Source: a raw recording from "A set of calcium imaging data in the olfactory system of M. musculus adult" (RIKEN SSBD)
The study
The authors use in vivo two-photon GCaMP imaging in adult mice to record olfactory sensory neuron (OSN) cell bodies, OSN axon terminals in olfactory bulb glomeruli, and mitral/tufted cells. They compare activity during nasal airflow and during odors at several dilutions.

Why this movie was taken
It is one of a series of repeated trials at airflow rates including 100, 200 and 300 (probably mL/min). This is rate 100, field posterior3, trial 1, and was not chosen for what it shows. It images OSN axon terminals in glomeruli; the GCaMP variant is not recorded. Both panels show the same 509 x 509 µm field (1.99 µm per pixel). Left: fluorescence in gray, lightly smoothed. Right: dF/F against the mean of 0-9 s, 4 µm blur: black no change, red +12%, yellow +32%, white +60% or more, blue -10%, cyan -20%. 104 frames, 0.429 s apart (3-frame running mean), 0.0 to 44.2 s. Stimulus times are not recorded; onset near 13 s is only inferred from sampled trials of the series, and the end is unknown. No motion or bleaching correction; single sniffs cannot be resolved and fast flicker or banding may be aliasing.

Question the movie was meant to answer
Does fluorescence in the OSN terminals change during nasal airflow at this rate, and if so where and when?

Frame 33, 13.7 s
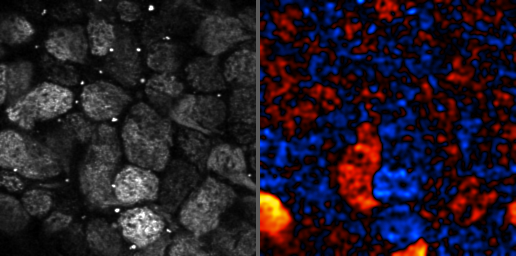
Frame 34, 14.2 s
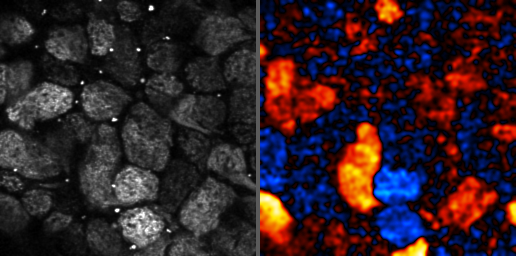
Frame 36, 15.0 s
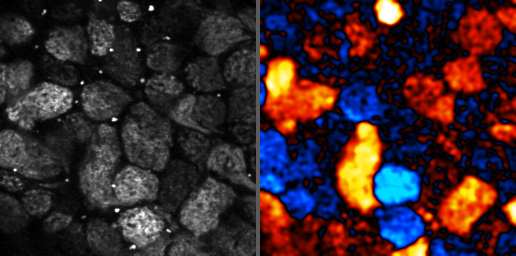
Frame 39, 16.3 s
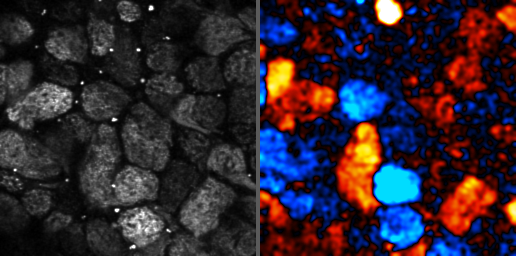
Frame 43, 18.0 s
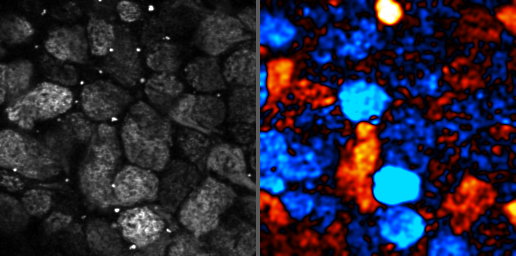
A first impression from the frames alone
Airflow strips resting calcium from the brightest OSN terminals: about -30% in one, half that in its equally conspicuous neighbour. Seen: the upper bright glomerulus fills to its outline with a loss that passes the -20% display limit by 16.3 s. In raw fluorescence it reaches about -30% and comes to look like its ordinary neighbours; the lower one stops near -15%. Inference: at least about 30% of the upper glomerulus's resting fluorescence depends on removable calcium, so its brightness is partly tonic presynaptic activity and not only expression or density. The background predicts only a change with airflow, not a loss this large. Airflow could reduce tonic OSN firing, or the terminals could receive presynaptic inhibition. The bright elongated glomerulus is excited instead, so resting brightness does not set the sign.

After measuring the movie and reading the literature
Nasal airflow dims some smell-input terminals at rest
In one imaged patch of a mouse's olfactory bulb, airflow through the nose reversibly lowered the calcium-sensor signal in 10 of 30 measured clusters of smell-nerve endings, by about 30% in one brightly resting cluster and half that in its brighter neighbour, while others lit up; the cause was not tested.

What is missing comes first: no calcium-insensitive label, drug, naris block, cell-body imaging or second field was available, so the cause is untested.

The dip is real. The upper bright glomerulus (A) falls in 6 of 6 movies of this field. At rate 100, with the panel's black point restored, it loses 29.6 +/- 0.9% over four trials, and the lower bright one (B) 15.2 +/- 0.3%; if that offset is detector pedestal, 36% and 18%. A reaches half its fall at 15.0 s and half recovery at 27.9 s. All its unsaturated pixels fall by nearly one factor with texture kept (r 0.97), the image moves <=0.2 pixel, and the neighbour across the border rises. Frame averaging, baseline choice and display scaling alter size and timing but cannot create this.

It is not confined to the brightest pair. Of 30 measured glomeruli, 10 fall by more than 5% in 4 of 4 rate-100 trials and 4 rise. A third one (C), less than half as bright as A, loses 21%. Brighter glomeruli tend to fall more (rho -0.48 over 30 ROIs; -0.20 to -0.32 over tiles), which lends some support to the first reader's view that brightness is partly tonic activity. The exceptions are large: B is brightest and loses half of A's share, and the third brightest, D, rises. The two-to-one ratio of A to B holds in 4 of 4 trials at rate 100 and in neither higher-rate trial.

If the fall is calcium, then about 30% of A's resting signal can be removed. Two causes fit. Airflow may lower tonic drive in some receptor types, mechanically or through a trace inhibitory odorant (50%), or bulbar interneurons may inhibit the terminals (40%). Against a simple inhibition proportional to excitation, A stays flat and 3 of 10 dippers weaken or reverse from rate 100 to 300 while summed increases grow 3.5-fold. In its favour, 6 of 10 deepen, and the dips reach half-size about 1.3 s after the excited neighbour, a lag that indicator decay could also give. Only one trial was seen at each higher rate. I regard the choice as nearly open.

The probable source, Iwata et al. 2017 (inferred), was unreadable, and a file named Fig1D may well be plotted there. The nearest paper opened, PMC13116878, reports tonic glomerulus-specific calcium that nostril plugging lowers. What is left is that imposed airflow lowers it, trial by trial, in particular OSN glomeruli. That is a sound, modest new case of a known kind.

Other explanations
1. Presynaptic inhibition of OSN terminals (GABA-B, D2) recruited by excited neighbours: about 40%. For: 6 of 10 dippers deepen with flow; dips lag excitation (A half 15.0 s, C 15.9 s, E 13.7 s); A abuts E. Against: A flat and 3 of 10 weaken or reverse while excitation grows 3.5-fold; but saturation in A and direct excitation in the other three would rescue it. The lag could be GCaMP decay plus averaging, so undecided.
2. Motion or focus: <3%. Shift <=0.2 px, texture kept (r 0.97), opposite signs across a shared border.
3. Blood-volume absorption: about 3%; sharp borders argue against it, but a small part of weak broad dips (F -0.03) could be this.
4. pH or other calcium-independent quenching: about 4%; not testable here.
5. Bleaching: excluded as the cause by recovery.
6. Loss of a breathing-driven resting input on switching to the imposed flow: a sub-case of the main explanation, not separable, because the breathing protocol is unrecorded.

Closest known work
Nearest opened: PMC13116878 (passages): glomerulus-specific tonic resting calcium in awake mice, lowered by TTX, dichlobenil and nostril plugging, said to permit graded decreases. Same: tonic, partly airflow-related glomerular calcium. Left as new: here imposed airflow itself lowers the signal, in OSN terminals, per glomerulus and trial-locked.
PMC3578271 (passages): odor-inhibited juxtaglomerular cells are tonically active and lose calcium as firing falls. Differs: postsynaptic cells, odor.
PMC6597857 (passages): clean-air inhalation suppresses 21 of 231 superficial tufted and 2 of 89 mitral cells. Differs: output cells.
PMC7335155 (passages): OSN mixture antagonism; GABA-B/D2 named as alternative. Differs: reduced excitation, no below-baseline dip in the passages read. It cites Inagaki et al. 2020, 'Widespread inhibition, antagonism, and synergy in mouse OSNs in vivo'; not found in open search, title only.
PMC7744432: tried, not open. PMC9352350, PMC10904487: passages searched, nothing relevant.

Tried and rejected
Motion/focus: rejected. Bleaching: rejected by recovery. Raw-data processing: the left panel's black point inflates the dip (-36% vs -30%), clipping slightly hides B's; the 3-frame mean and 0-9 s baseline cannot produce a 10 s fall several times A's 0.03-0.08 pre-onset range, but they blur onset order. The excerpted sheet was replaced by all 104 frames.
'Airflow strips the brightest terminals' as a rule: not rejected outright; a moderate trend exists (ROI rho -0.48) with large exceptions. My earlier description of the relation as only loose was too strong.
One field-wide inhibition strictly proportional to excitation: disfavoured (A flat, 3 of 10 weaken), though 6 of 10 deepen. Ordering by onset: inconclusive.

